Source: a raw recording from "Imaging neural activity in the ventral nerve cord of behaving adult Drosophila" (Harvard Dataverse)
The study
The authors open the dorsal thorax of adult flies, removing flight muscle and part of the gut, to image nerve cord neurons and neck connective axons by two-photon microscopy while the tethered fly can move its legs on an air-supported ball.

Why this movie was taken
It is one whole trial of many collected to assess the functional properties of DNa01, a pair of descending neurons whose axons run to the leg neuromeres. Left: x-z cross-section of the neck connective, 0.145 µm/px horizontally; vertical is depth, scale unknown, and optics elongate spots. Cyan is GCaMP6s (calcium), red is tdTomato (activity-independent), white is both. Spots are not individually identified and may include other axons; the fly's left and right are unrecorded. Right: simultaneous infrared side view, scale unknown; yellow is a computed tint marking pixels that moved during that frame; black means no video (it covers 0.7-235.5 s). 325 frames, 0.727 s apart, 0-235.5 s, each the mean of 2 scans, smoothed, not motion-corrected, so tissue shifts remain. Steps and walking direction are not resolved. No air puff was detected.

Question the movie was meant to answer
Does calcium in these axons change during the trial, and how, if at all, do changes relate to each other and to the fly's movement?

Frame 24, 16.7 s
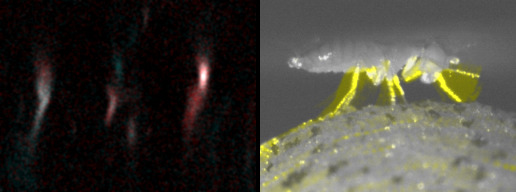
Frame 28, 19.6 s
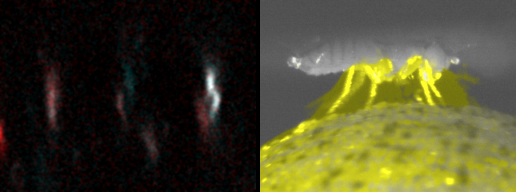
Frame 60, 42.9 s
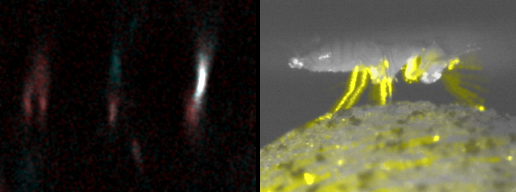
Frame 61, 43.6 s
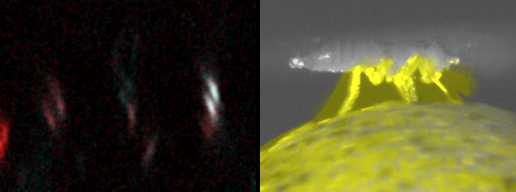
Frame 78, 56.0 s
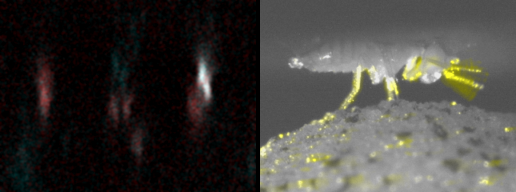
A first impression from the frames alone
There may be two kinds of stop: one recruits the quieter axon, one does not. At about 15.3, 146-147, 185.3 and 205.7 s the quieter axon gains GCaMP6s while the ball is still slowing, and the strong axon soon begins to lose its own. At 56.0 and 137.4 s the ball also stops with moving forelegs, yet the quieter axon stays mostly tdTomato and the strong one remains loaded. Because GCaMP6s rises slowly, recruitment probably begins before the halt. The stops might differ in whether they end with a turn, or in how abrupt they are.

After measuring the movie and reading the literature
Some stops coincide with a left-right activity switch
In one fly, the quieter of two steering-related nerve fibres gained calcium at 5 of 10 walking stops while the other lost it, but the same gain also occurs during walking, usually did not clearly come before the stop, and two kinds of stop were not seen in three other flies.

What speaks against the claim comes first. Measured strictly before the ball slowed, the quieter axon does not rise above chance over this fly's ten stops (p=0.23); only two of five recruiting stops show a clear earlier rise. No other fly of three shows the enrichment (7 of 51 stops). Turning and deceleration at individual stops could not be measured.

DNa01 axons carry signals tied to walking and steering. The first reader saw that the quieter axon gains calcium at some pauses and not at others. The pixels confirm this: GCaMP/tdTomato rises at all four named stops (15.3, 147.5, 185-186, 206.4 s) and at neither of the two named non-rising ones. The strong axon, however, falls at those too, and in the long pause after 137 s both run down. Four stops had been missed.

Large rises occur at 5 of 10 stops where one is expected (p=0.003), but this is p=0.057 at a looser threshold and 3 of 10, p=0.06 with a bright-pixel ratio. Clustering into two groups is borderline (p=0.03-0.08). Classes do not differ in pause duration, prior calcium or preceding ball tint.

The same rise is common in walking: 12 of 17 lie away from stops. The axons are anticorrelated in walking (r=-0.53). The strong axon drops by 0.13 at mid-walk rises, 0.22 at non-recruiting stops and 0.39 at recruiting ones, roughly the sum, although recruiting versus non-recruiting alone is p=0.087. Ball-streak pattern predicts the left-right difference two to three frames later, far from stops (r=0.36-0.38, none of 59 shifts as high), and in one of three other flies. Streak tilt at onset is higher at recruiting stops (p=0.024, uncorrected), but not as a three-frame maximum (p=0.21), and a non-recruiting stop had the highest tilt.

I infer a fall in walking drive that sometimes coincides with a steering exchange. The coincidence is seen; the turn and the cause are untested. Tissue shifts of 19-40 px accompany four of five recruiting stops; the 186 s rise, with a 1 px shift, and two large shifts without rises argue against an artefact but do not exclude a contribution. Two-scan averaging blurs onset by about a frame.

The source paper ties one-sided DNa01 events to ipsilateral turning. The nearest result, PMC12279373, shows depolarisation before ipsilateral turns, hyperpolarisation at stops and bilateral anticorrelation in turning. What remains new is only the coincidence at 5 of 10 stops in one fly. Two kinds of stop are not shown.

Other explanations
1. A distinct kind of stop with its own descending pattern: about 8%. For: 5 of 10 enrichment, mild bimodality. Against: both weaken with the robust ratio or a lower threshold, 0 of 3 other flies, same rise in walking, no general pre-halt rise. Duration (p=1.0), prior QL (p=0.58), prior QR (p=0.34) and preceding ball tint (p=0.61) do not separate the classes.

2. Chance coincidence in a few stops: about 10%. For: n=10, threshold chosen after looking, robust p=0.06. Against: p=0.003-0.02 at most thresholds.

3. Foreleg movement drives the quieter axon: about 9%. For: raised forelegs at 16.0 and 148-149 s. Against: also raised at 56.0 and 153.4 s without a rise.

4. Tissue-shift artefact: about 8%. For: 4 of 5 recruiting stops have shifts of 19-40 px, and the class difference, though not significant (p=0.135), goes that way. Against: 186 s rises with a 1 px shift; shifts of 14 and 21 px at 137 and 153 s give none; shift and QL correlate only at r=0.12 over the movie.

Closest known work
Nearest: PMC12279373 (opened, passages read; eLife 2025). DNa01 and DNa02 depolarise before ipsilateral steering and hyperpolarise when the fly briefly stops; paired DNa02 cells are anticorrelated in turns, and the paper says similar for DNa01 dual recordings. It supplies both components. Left as new: only that the exchange and the pause coincide at 5 of 10 stops in one fly.

PMC6197219 (opened; source): one-sided DNa01 events go with ipsilateral turns. Aligned on calcium events, not stops.

PMC12778575 (opened, passages): DNa01 right-left calcium difference tracks rotational velocity (10 flies); pivots and swerves distinguished. No stop classes in the passages read.

PMC11446846 (opened, passages): distinct halting mechanisms; forward walking can be suppressed while pivoting persists. DNa01 not found in the passages returned.

PMC9605690 (opened, passages): DN populations encode walking and turning, few encode resting. No DNa01 stop classes in the passages read.

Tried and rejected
Could not be run: yaw, deceleration and abruptness at single stops. Snapshot matching of ball texture gave inconsistent correlations of about 0.3-0.6 except in near stillness; yellow tint saturates near 0.97. Streak-model scores on the sharp, untinted stop frames are extrapolations and are not used.

Could processing produce it? Each frame averages two scans and tissue moves, giving doubled axons in many frames (e.g. 22, 190, 204), and both channels are smoothed and displayed at fixed contrast. Doubling affects red and cyan alike and the ratio traces last several frames, so it is unlikely to make the rises, but it blurs onset timing by about a frame, and a residual shift effect at 4 of 5 recruiting stops is not excluded. Few pixels saturate per frame (at most about 0.2% of the panel), but some do in the strong axon in over 100 frames, so QR highs may be clipped. ROIs include neighbouring red spots, diluting both ratios. The excerpted stills made the first reader miss four of ten stops.

